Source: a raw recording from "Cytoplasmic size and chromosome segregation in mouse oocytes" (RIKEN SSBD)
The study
The authors artificially decrease (halve) or increase (double) the cytoplasm of mouse oocytes, film them alongside controls, and ask whether cytoplasmic volume affects the acentrosomal spindle and the chromosomes in meiosis I.

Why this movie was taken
It is one of many live confocal recordings made to compare oocytes of different cytoplasmic size. Whether this one is halved, doubled or control was not recorded, nor was the stage at the first frame. Left panel: fluorescence, a maximum projection of 11 planes 4 µm apart, so depth is lost. The archive names no markers; green (EGFP channel) is probably spindle microtubules and magenta (mCherry channel) probably chromosomes, both inferred. Right panel: transmitted light, middle plane only. 200 frames, about 5.04 min apart, from 0 to 1003 min; 23 are missing and black. 0.119 µm per pixel, field 53 µm, so the whole oocyte may not be in view. Jumps of the whole field are probably microscope re-centring. Images are smoothed, gamma 0.8, with fixed contrast per channel; a weak channel may show mostly background, and bleaching is uncorrected. No stimulus or treatment time is given.

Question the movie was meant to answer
How do the signals in the two channels change in shape, position and arrangement over time in this oocyte, and, across the collection, does this depend on cytoplasmic size?

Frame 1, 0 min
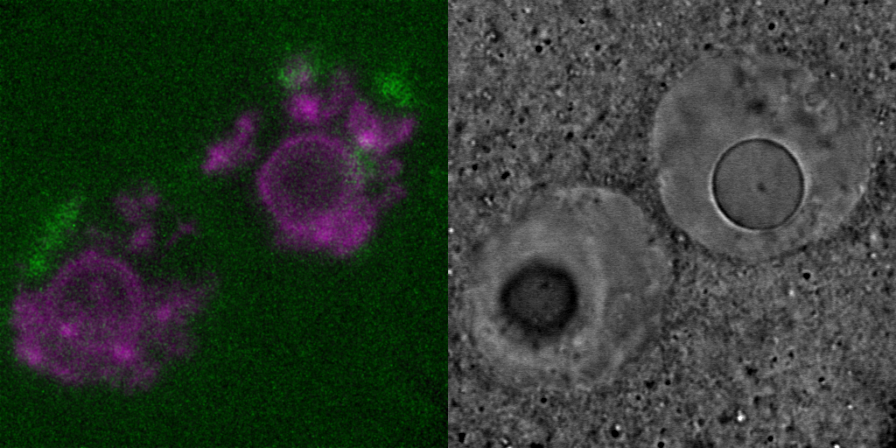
This mouse oocyte is still in prophase I, before nuclear envelope breakdown: transmitted light shows two intact, round germinal vesicles, each about 25 µm wide, with a large nucleolus. The granular cytoplasm runs between them with no visible membrane, so this is probably a fused oocyte carrying two nuclei, which fits the enlarged-cytoplasm group, although the record does not confirm it.

Chromatin, the probable mCherry signal, forms a rim around each nucleolus with condensed clumps reaching outward. This resembles the surrounded-nucleolus arrangement that, in other work, marks fully grown oocytes able to resume meiosis. The probable microtubule marker is concentrated in a few patches, mostly at the nuclear edges, likely microtubules around acentriolar organizing centres (MTOCs); no spindle exists yet. One patch overlaps a nucleus, but the projection cannot show whether it lies above or below it.

Normally, rising CDK1 activity dismantles the envelope, MTOCs fragment, and microtubules nucleated there and around chromosomes self-organize into a bipolar spindle without centrosomes. Bivalents align, then homologues separate into egg and polar body. The study asks whether cytoplasmic volume alters this process, perhaps by diluting nuclear factors or changing spindle scaling. Two nuclei here would add a complication, because both chromosome sets could share one cytoplasm.

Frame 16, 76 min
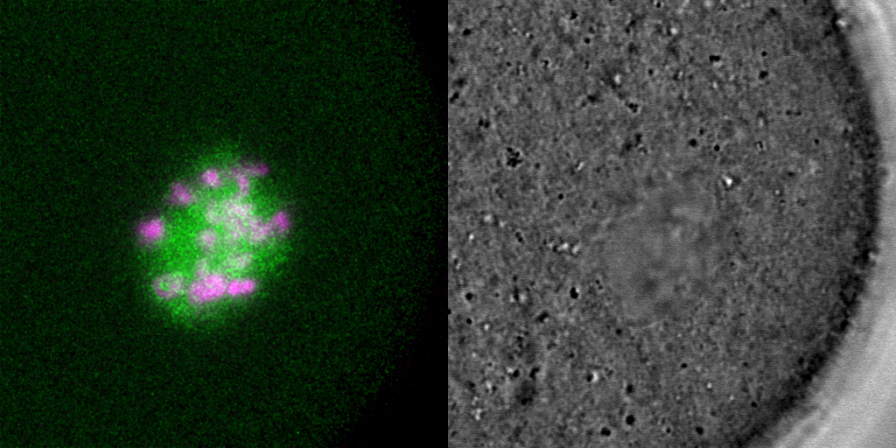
The oocyte has resumed meiosis and begun building a spindle. First the two nuclei separate: their nucleoli lie about 22–29 µm apart through 20 min but 42 µm apart at 40 min, through movement in the cytoplasm or a turn of the oocyte that reveals hidden depth. Both nuclei persist at 40 min; by 45–50 min both have lost their sharp boundaries while their chromatin condenses, so the envelopes broke down nearly together, probably driven by CDK1 in a shared cytoplasm.

Chromatin released from the nucleolar surface condenses into thick clumps, which draw together by 60 min. By 76 min they have resolved into compact bodies, probably bivalents, one of them ring-like. The probable microtubule marker, faint until 60 min, now fills a ball about 20 µm wide around and between them. This rapid rise suggests assembly promoted by chromatin (RanGTP in other work) and MTOCs, whose separate contributions are not resolved here.

The ball probably holds only one nucleus's chromosomes, because its total chromosome signal at 60–66 min matches that of one condensed nucleus at 50 min. The other set was some 40 µm away when the field re-centred, and its fate is not shown. No poles or metaphase plate exist yet.

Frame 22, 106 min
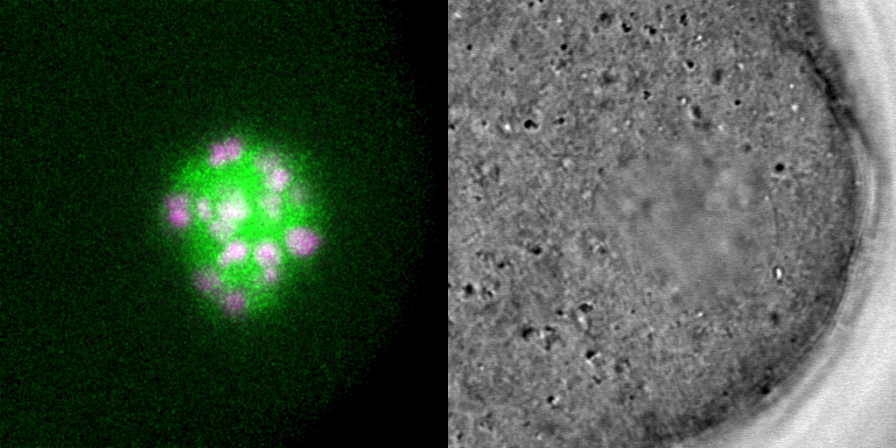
The oocyte is adding microtubules to the ball rather than enlarging it or making it bipolar. The ball stays about 20 µm across while the probable microtubule marker brightens steadily, most strongly in its interior by 106 min. The surrounding cytoplasm does not brighten in parallel, so this more likely reflects local polymer gain than rising reporter expression.

The chromosomes become rounder and better separated, some now appearing as two-lobed bodies, as expected of condensing bivalents. A group crowded into a bar at one side through 91 min spreads apart from 96 min onward. Several bodies remain at the ball's rim throughout, though those over the centre may also be on its surface, since the projection hides depth. In other mouse oocytes, microtubule forces move bivalents outward before arranging them in a belt; this looks like the scattered stage before that.

The nearest cortex also comes closer, from about 25 to 20 µm from the ball's centre. The ball may be moving, but the cortex facing it becomes more curved over the same time, so reshaping of the oocyte could contribute as much. No focused poles or equator are visible.

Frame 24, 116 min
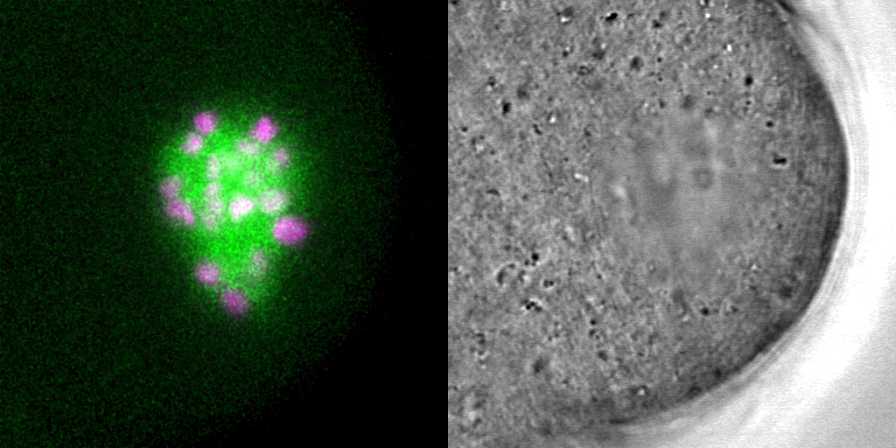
The microtubule ball is starting to lose its round symmetry, although it is not yet a bipolar spindle. Between 106 and 116 min the mass lengthens from about 21 to 25 µm while its width stays near 18 µm, and it tapers toward one end. Chromosomes sit at the tip of the taper and others spread apart across the broad end. Motors sliding and sorting microtubules probably drive this, as kinesin-5 does in other mouse oocytes (PMC12457643), but tilting of an already uneven mass could contribute in projection.

More chromosomes now stand out at the rim, many well separated, which supports the outward movement suggested earlier; others still overlie the interior. With bivalents even at the narrow tip, no chromosome-free pole or equatorial belt has formed. The microtubule marker no longer brightens clearly, so rearrangement may now outweigh net polymer gain.

The nearby cortex continues to approach, from about 11–12 to 9–10 µm from the edge of the mass, while it keeps curving more sharply around it. Migration of the spindle and reshaping of the oocyte cannot be told apart here.

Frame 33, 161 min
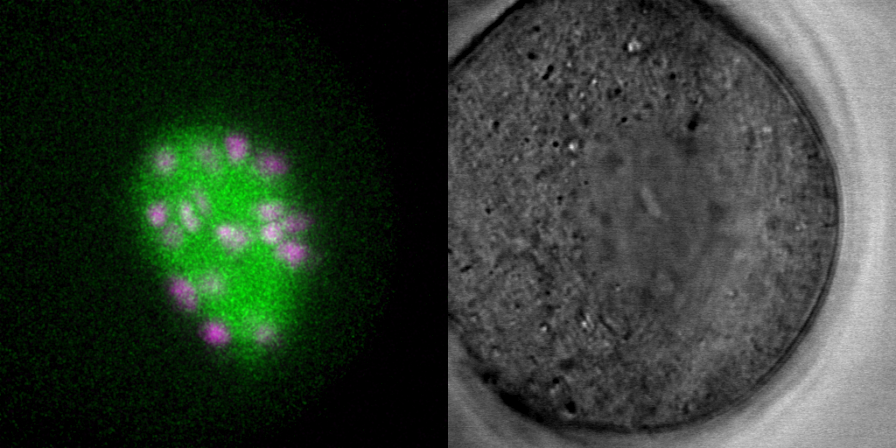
The microtubule ball is slowly becoming a broad barrel, a step toward bipolarity. Until about 151 min the mass stays pear-shaped and roughly 25 µm long, but its narrow end gradually fills out. By 161 min it measures about 29 µm at similar width, and the probable microtubule marker extends past the chromosomes as blunt, unfocused ends. Continued motor-driven sorting probably underlies this, but the long axis has also swung, so rotation into the projection plane may add to the late lengthening.

The bivalents keep rearranging, with several paired or two-lobed. At 161 min many lie across the middle, including a cluster on the cortex-facing side, while others remain near both ends. This could be the start of a belt, but it is not alignment.

The oocyte is changing shape around the spindle. The cortex facing it curves ever more tightly, to a radius near 27 µm, and from about 126 min a concave notch sets this part off as a rounded lobe, visible in both transmitted light and the fluorescence projection. A fused oocyte with a neck could look like this, but in a one-nucleus oocyte of the same collection the cortex beside the spindle also tightens, so the lobe does not prove fusion. The spindle's edge stays about 8–10 µm from the cortex.

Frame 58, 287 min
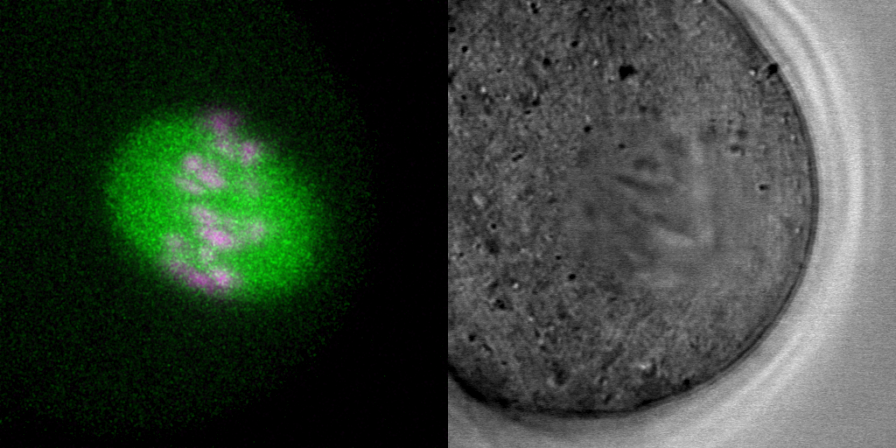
The oocyte now has a bipolar spindle with its bivalents gathered in a belt, so it has reached prometaphase–early metaphase I, about 4 h after envelope breakdown. The mass first stretches to its greatest length, about 30–32 µm around 170–220 min, yet chromosomes still sit at the rim and near both ends, so the cluster at 161 min was not yet a lasting belt. By 247 min the mass is shorter and rounder, and one end is clearing of chromosomes. By 267 min it is about 28 µm long again, with chromosome-free, still blunt poles.

The new long axis points more toward the cortex than the earlier one. Either the spindle rotated, or motors re-sorted microtubules along a new axis; the projection cannot decide. Kinetochore pulling and chromokinesin pushing probably gather the bivalents. At 287 min several are elongated along the spindle, suggesting tension, but the belt remains uneven.

The spindle's edge comes within about 5 µm of the cortex by 186 min, as the elongated mass swells toward it, and stays at about that distance while the axis changes. The spindle centre barely moves, remaining 17–19 µm from the cortex. Homologues have not separated.

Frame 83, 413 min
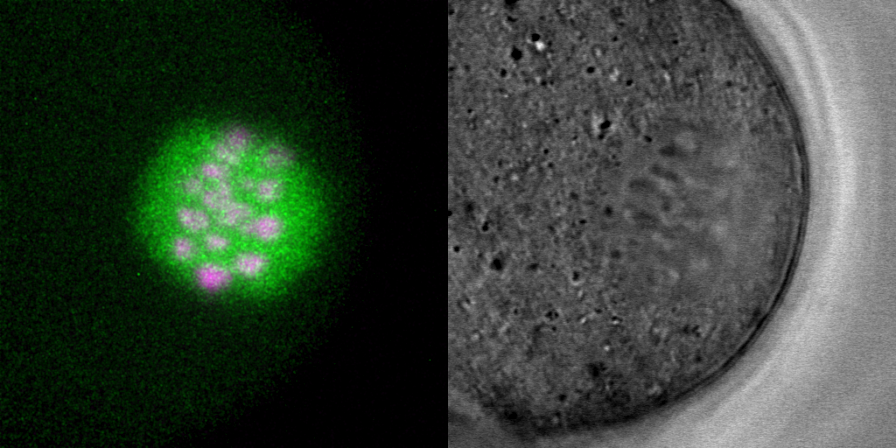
The oocyte remains in prometaphase-metaphase I about 6 h after envelope breakdown, with homologues still joined and a belt that tightens once and then loosens. Around 307–318 min the bivalents line up in a narrow bent column across an oval spindle about 28 µm long, with one or two standing off at the edge. From 328 min the spindle shortens, and by 343 min the column has opened into a wide group of separate bodies. It partly narrows again near 363 min, then stays broad through 413 min, leaving only shallow clear zones on each side of a nearly round spindle, about 23 by 21 µm.

The simplest explanation is that the spindle tilts, foreshortening it and showing its chromosome disc more face-on. Real shortening with unstable alignment would look similar, and the projection cannot separate them. The study's authors link large cytoplasm to poorly focused poles and unstable alignment, but this movie alone cannot test that.

At 373 min several bivalents stretch toward the cortex, suggesting tension and an axis turned further that way. The spindle centre draws about 3 µm nearer the cortex by 413 min, to roughly 15 µm, possibly early actin-driven migration, although a change in the oocyte's shape or focus could contribute.

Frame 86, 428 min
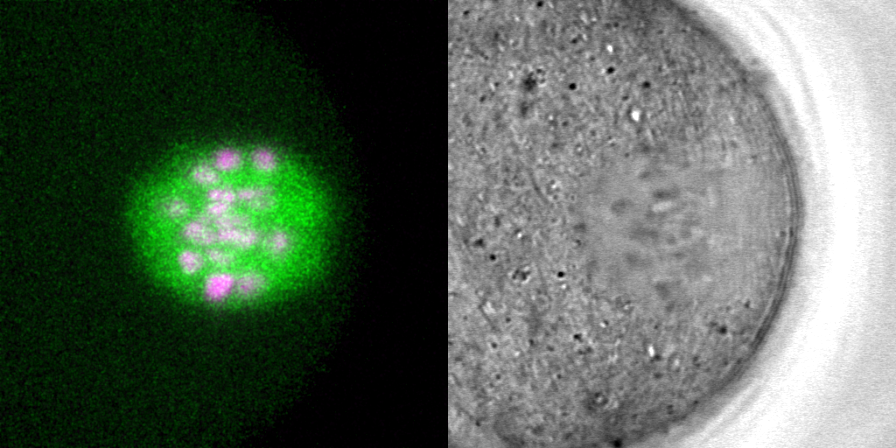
The oocyte is still holding metaphase I-like tension without committing to anaphase, while the spindle swings its axis more directly toward the nearby cortex. The spindle goes from nearly round to a mild oval, about 25 by 20 µm, and the band of bivalents, slanted at 413 min, comes to lie more nearly parallel to the cortex. The clear zones toward both poles are slightly easier to see, which modestly favours the earlier tilt explanation over lasting spindle shortening, though re-sorting of microtubules remains possible.

The bivalents still shuffle between frames and do not tighten into a plate. Several central ones stretch along the spindle axis, most clearly at 423 min, as expected if their kinetochores are pulled toward opposite poles. Others stay out at the band's edges, and no two separating sets appear.

The spindle centre stays about 15 µm from the cortex, so this is reorientation rather than clear migration. The cortex-facing pole now lies within roughly 3 µm of it, probably mainly because of the axis change.

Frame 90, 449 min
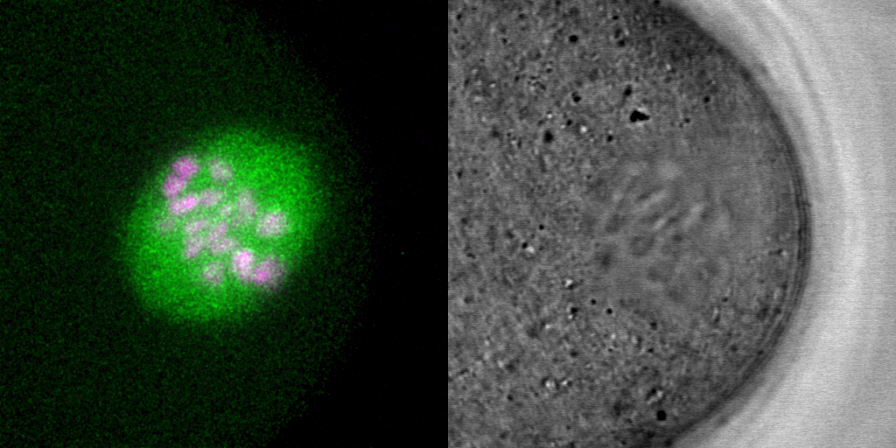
The spindle is still holding joined bivalents in metaphase I, but it has turned away from the cortex-directed axis seen at 428 min. Between 428 and 444 min the belt and poles swing together by roughly 45–55°, then the turn largely stops, leaving the axis oblique to the cortex. The bright bivalents at the belt's edges keep their neighbours, and the stretch of the central bivalents turns with the axis, so this is rotation of the intact spindle rather than re-sorting of microtubules. A large dark granule beside the spindle barely moves from 433 min onward, which argues against the whole oocyte turning.

The earlier swing toward the cortex was therefore not a lasting commitment. Cytoplasmic actin forces or flow may turn a spindle that is only weakly anchored here; its centre is, if anything, slightly farther from the cortex, about 17 µm compared with 15–16 µm.

Most central bivalents lengthen along the spindle, clearest at 444 min, consistent with tension. Outlying ones persist, the poles remain broad, and no homologue sets separate.

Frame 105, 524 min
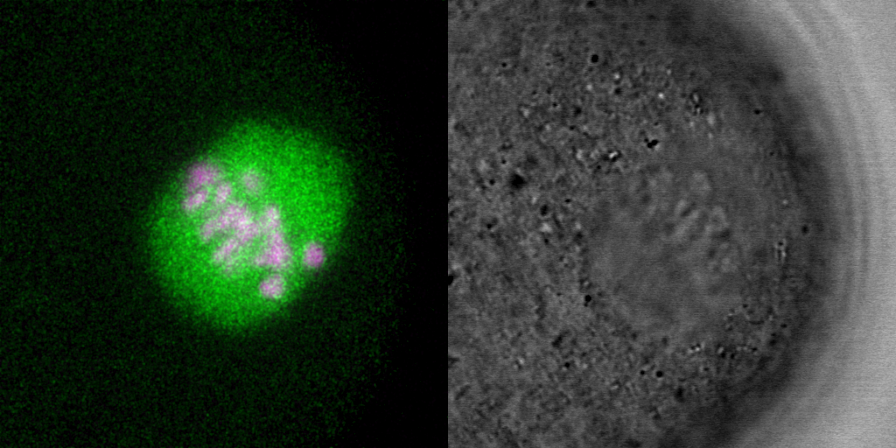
The oocyte still holds its bivalents in metaphase I, almost 8 h after envelope breakdown, and its spindle briefly shows a clear side-on view. The belt is still broad at 474 min, but by 499 min it has narrowed to a slanted band. The spindle reaches about 28 by 20 µm, with large chromosome-free zones and an axis closer to parallel with the nearby cortex. Regaining its earlier length supports tilt as the main cause of the earlier rounding, although real elongation with better alignment could contribute. By 524 min it is rounder again, about 25 by 22 µm, so neither the orientation nor the narrow belt has settled.

One bivalent stands about 4 µm from its neighbours at the cortex-facing margin at 514 and 524 min, probably poorly aligned, though a tilted disc could exaggerate the gap. Central bivalents remain joined and often stretched along the spindle. The poles stay broad, and the spindle centre shows no sustained approach to the cortex.

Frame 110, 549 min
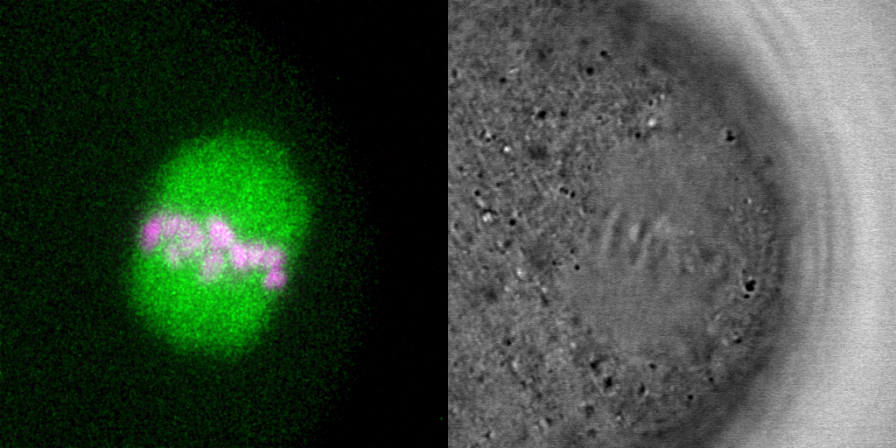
The oocyte is still in metaphase I, with its bivalents in the narrowest belt for some time, but homologues remain joined and anaphase has not begun. The spindle swings by roughly 25–30° over the interval, bringing its axis close to parallel with the nearby cortex. The belt stays broad through 544 min, then appears as a band mostly 5–6 µm thick at 549 min. Meanwhile the spindle regains about 28 by 20 µm, with large clear zones toward both broad poles. Such abrupt, joint narrowing and lengthening fits the disc turning edge-on better than sudden congression, repeating the view at 499 min.

The outlying bivalent is still apart at 529 min, but bodies at that margin lie close to the belt by 539 min and continue its line at 549 min. Its kinetochores may have drawn it in, although tilt could have exaggerated the gap. In transmitted light, central bivalents form parallel streaks along the spindle, supporting tension between opposite poles. The spindle centre stays about 15 µm from the cortex, so turning still has not become migration.

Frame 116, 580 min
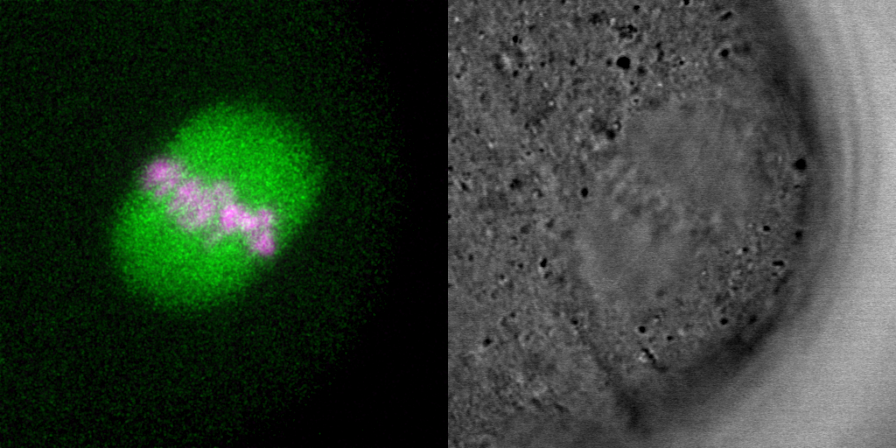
The oocyte still holds its bivalents under tension in metaphase I, and its spindle keeps turning without starting anaphase. The spindle keeps its length, about 28 by 20 µm, while its outline turns by about 25° and the belt by only about 10–15° in the same direction, leaving it oblique to the nearby cortex. That is mostly rotation of the structure, with some shift of the bivalents relative to the poles, and the centre comes no closer to the cortex.

The belt does not stay narrow. By 565–570 min several bivalents are drawn out as parallel rods along the spindle, and one at the cortex-facing margin sits off the line; by 580 min the band is compact again. With length unchanged, tilt explains this less readily than before, so kinetochores may be oscillating, though a roll of the disc could contribute.

From about 570 min the cell surface shows a notch, with a dark line running inward toward the inner pole. It resembles the notch beside the spindle at 126–156 min, so it may be the same fold or neck at the edge of this lobe. Because homologues remain joined, it cannot be called cytokinesis.

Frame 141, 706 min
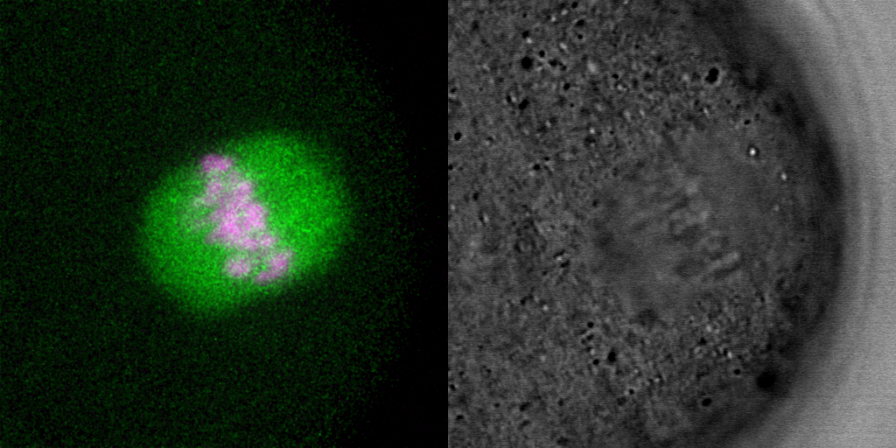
The oocyte is still held in metaphase I about 11 h after envelope breakdown, with no homologue separation. Two other oocytes of this collection, imaged at nearly the same interval, separated homologues about 8 h after breakdown. The wait is still not extraordinary: in one published culture only about 60% of mouse control oocytes had extruded a polar body by 12 h (PMC4418673). A spindle checkpoint kept active by unstable attachments, which would restrain APC/C, is one possible cause; imaging stress is another, and this movie tests neither.

Between 580 and 620 min the belt turns by about 40° and the outline by about 15–20° the same way, turning one broad pole toward the cortex. The axis then wobbles, pointing most directly there around 685–690 min and turning partly back by 706 min. The spindle shortens modestly, to about 25–26 by 20 µm, possibly by tilt, and its centre makes no lasting approach to the cortex.

The belt is fairly compact at 645 min but uneven again from 665 min, with bodies off its line at 706 min. Several bivalents, including one at the belt's edge, form rods along the axis, supporting continued tension.

The notch reappears faintly at 625–635 min but does not deepen into a furrow.

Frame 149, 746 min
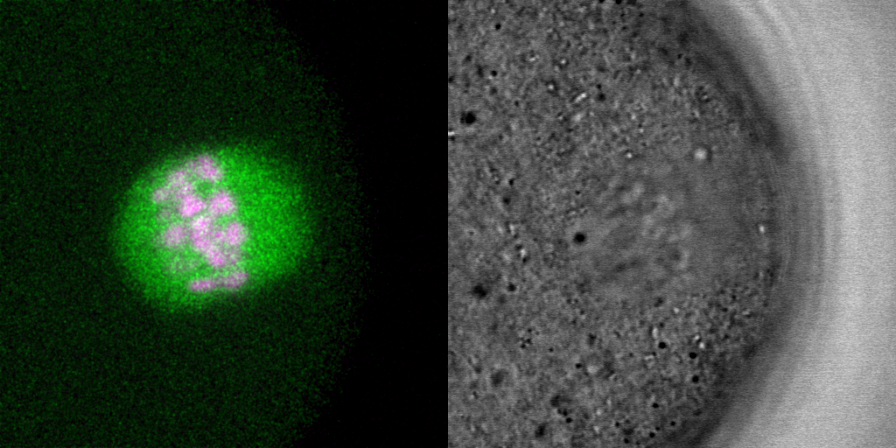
The oocyte still shows no clear anaphase nearly 12 h after envelope breakdown, and its belt of bivalents loosens again rather than tightening into a plate. The belt's slant wobbles through 726 min while bodies begin to stand out from it. By 746 min it has swung back by about 20°, and the bodies spread over a band about 10 µm deep, with gaps between them. The spindle's outline turns less, by about 10° toward the cortex over the interval, so much of the swing is bivalents moving within the spindle or the disc rolling rather than the whole spindle turning.

The spindle shortens little, to about 24 by 20 µm, so a tilted disc may explain part of the spread, but bivalents slipping from the equator could add to it. Such slipping would fit attachments still being corrected. At one edge, a two-lobed rod about 6 µm long lies along the axis: probably a stretched bivalent, although two neighbours or early separation of one pair cannot be excluded. The remaining bodies do not form two opposing sets.

The cortex-facing pole appears slightly closer to the surface, but the focus at the rim also changed, so migration remains unproven.

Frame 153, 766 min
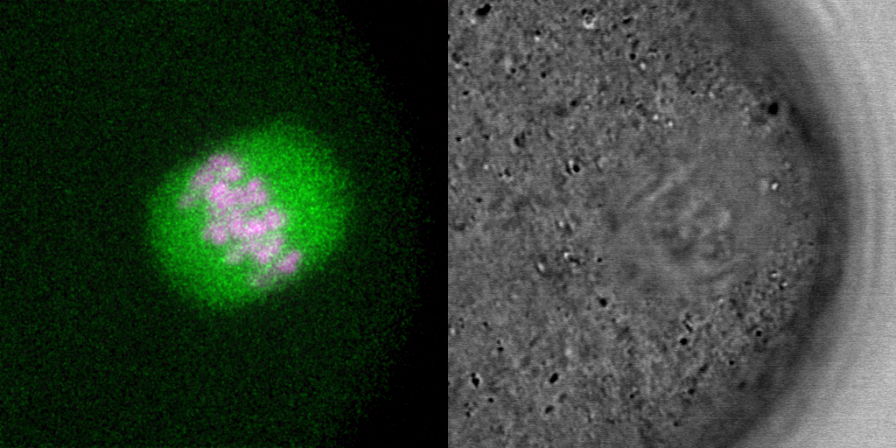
The oocyte still holds its bivalents joined in metaphase I, more than 12 h after envelope breakdown, while its spindle turns away from the direct cortical axis it had at 746 min. Axis and belt swing together by roughly 15°, leaving the spindle oblique to the cortex. Its size stays near 25 by 20 µm, and its centre remains roughly 17–20 µm from the cell's edge, so this is again turning without visible migration.

The belt is still broad at 751 min, tightens to about 6 µm at 761 min, and reopens to 8–9 µm by 766 min. A slight roll of the disc or oscillating kinetochores could explain this, so the loosening at 746 min was not lasting slippage. The two-lobed rod at the belt's edge persists and turns with the axis, which favours one stretched bivalent over early separation. By 766 min several bodies lie as rods along the spindle, consistent with strong tension, but no chromosome-free gap divides them into two sets.

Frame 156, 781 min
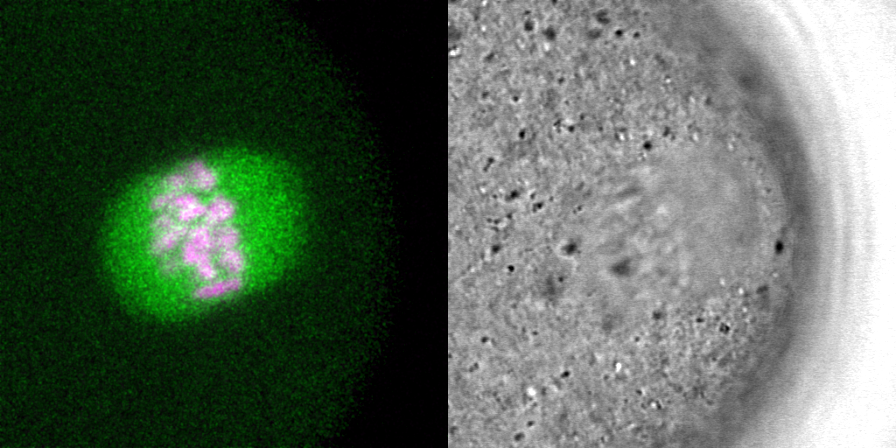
The oocyte is still in metaphase I more than 12 h after envelope breakdown, and its bivalents rearrange while the spindle itself stays nearly still. The belt's slant turns back by about 15°, mainly after 771 min, but the spindle outline keeps its axis within about 5°. This is therefore more likely bivalents shifting within the spindle, or the disc rolling about the axis, than another swing of the whole structure. The spindle stays near 25 by 19 µm, and its centre comes no closer to the surface.

Pulling on the bivalents remains evident. At 776 min several lie as rods along the axis, and the edge body becomes a single, well-defined rod nearly 6 µm long by 781 min, further supporting one stretched bivalent.

The belt also broadens to roughly 10 µm, with bodies along both faces and others between them. A roll of the disc, unstable alignment or strong stretching before anaphase could explain this; with bodies still bridging the middle and no spindle elongation, it is not yet homologue separation.

